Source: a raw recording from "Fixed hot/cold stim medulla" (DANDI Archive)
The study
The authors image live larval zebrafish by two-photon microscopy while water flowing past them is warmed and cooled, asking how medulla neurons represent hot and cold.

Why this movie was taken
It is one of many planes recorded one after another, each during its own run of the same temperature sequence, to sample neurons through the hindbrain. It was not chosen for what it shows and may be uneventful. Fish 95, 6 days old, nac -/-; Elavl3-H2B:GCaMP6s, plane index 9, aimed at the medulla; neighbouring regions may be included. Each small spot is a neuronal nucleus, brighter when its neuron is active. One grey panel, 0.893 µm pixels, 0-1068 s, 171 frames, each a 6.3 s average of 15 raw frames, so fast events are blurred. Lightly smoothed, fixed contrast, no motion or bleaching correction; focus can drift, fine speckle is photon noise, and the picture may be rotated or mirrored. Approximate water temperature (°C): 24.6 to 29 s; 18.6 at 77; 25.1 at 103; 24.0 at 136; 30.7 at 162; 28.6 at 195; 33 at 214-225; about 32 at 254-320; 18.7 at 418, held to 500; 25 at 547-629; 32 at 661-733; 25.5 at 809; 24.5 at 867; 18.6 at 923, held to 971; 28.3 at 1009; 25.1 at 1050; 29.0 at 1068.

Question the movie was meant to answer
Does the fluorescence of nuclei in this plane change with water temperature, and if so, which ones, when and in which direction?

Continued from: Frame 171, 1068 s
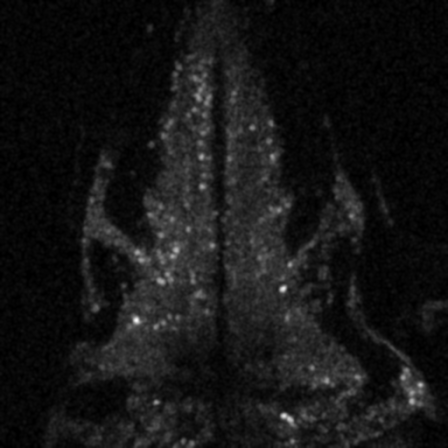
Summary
Elavl3-driven H2B-GCaMP6s reports summed recent firing in hindbrain neurons, which probably receive temperature signals from trigeminal and other somatosensory afferents. Cooling accompanied broad, two-sided activity in the medulla and the ganglion-like strips at 57–94, 364–434, 798–829 and 905–942 s, strongest the first time. In the long cold holds this activity fell by a quarter to two thirds before rewarming, leaving a sustained remainder that was larger in one half. Many neurons therefore seem to follow falling temperature and adapt, and others absolute cold.

Warming accompanied shorter bursts in the lateral medulla and strips at 157, 641, 993 and 1011 s, several with stretched nuclei that betray movement. Lateral groups also lit up from 207 to 283 s and at 672–723 s near 32 °C. The rise at 1068 s was weak. The medulla also flared at 603 and 622 s in steady 25 °C water, so not every event needs a temperature change.

The main limit is that the imaged depth itself followed recent temperature change, moving one way in cooling, the other in warming, and relaxing during holds. It did so in the three other recordings compared as well, two of this fish and one of another. Different neurons were therefore sampled in cooling and in heat.

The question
The movie answers it partly. Many medulla nuclei on both sides brighten during cooling. The best evidence avoids the depth shift: signal nearly doubled at 57–69 s and rose about one and a half times at 905–911 s while the nuclear pattern held, and fell by a quarter to a third at 402–434 s at constant depth. Two other planes of this fish brightened caudally in the same three main coolings, by about 28–45%; adaptation in the second cold hold was seen in only one of them. In heat, lateral medulla groups brighten and some persist; in both other planes they stayed about 30% brighter through the hot holds, which supports sustained heat coding. A cluster medial to one strip junction was bright in both hot holds and nearly dark at a comparable depth near 25 °C. A separate strip-junction cluster was brightest in cold (484–503, 942–974 s) but also visible near 25 °C. Background activity varies too: at matched depth and temperature the medulla was twice as active at 19 s as at 861 s. Depth shifts and unmeasured behaviour prevent firm assignment of most individual nuclei.

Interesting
1. The strips beside the ear-like pockets burst with the lateral medulla during warming, often with tissue displacement, but also brighten during cooling. They may hold lateral-line or vestibular neurons reporting self-movement rather than dedicated thermosensory neurons. Another fish burst at steady 25 °C, near 605 s, which favours behaviour as one trigger. Low to moderate confidence. Record tail motor activity, repeat under paralysis, and identify the strips with ganglion markers.

2. Two small clusters about 25 µm apart near one strip junction behave oppositely: the one at the strip's end is brightest in cold, the one inside the medulla in heat. Sustained cold and heat signals could run in parallel beside adapting ones. Moderate confidence for the heat cluster, lower for the cold one. Image volumes with motion correction, and hold several temperatures in random order.

3. A rostrolateral hindbrain group is strongly active on one side near 69, 804, 930 and 980 s, and on both sides near 408 s. All these times fall during or just after cooling or in the cold, yet it waxes and wanes within the cold hold. It could be a cerebellar or turning-related circuit engaged by cold-evoked arousal. A tilted plane could also hide its partner. The recurrence is fairly secure, the interpretation weak. Image both sides at matched depths while tracking turns, then compare fish.

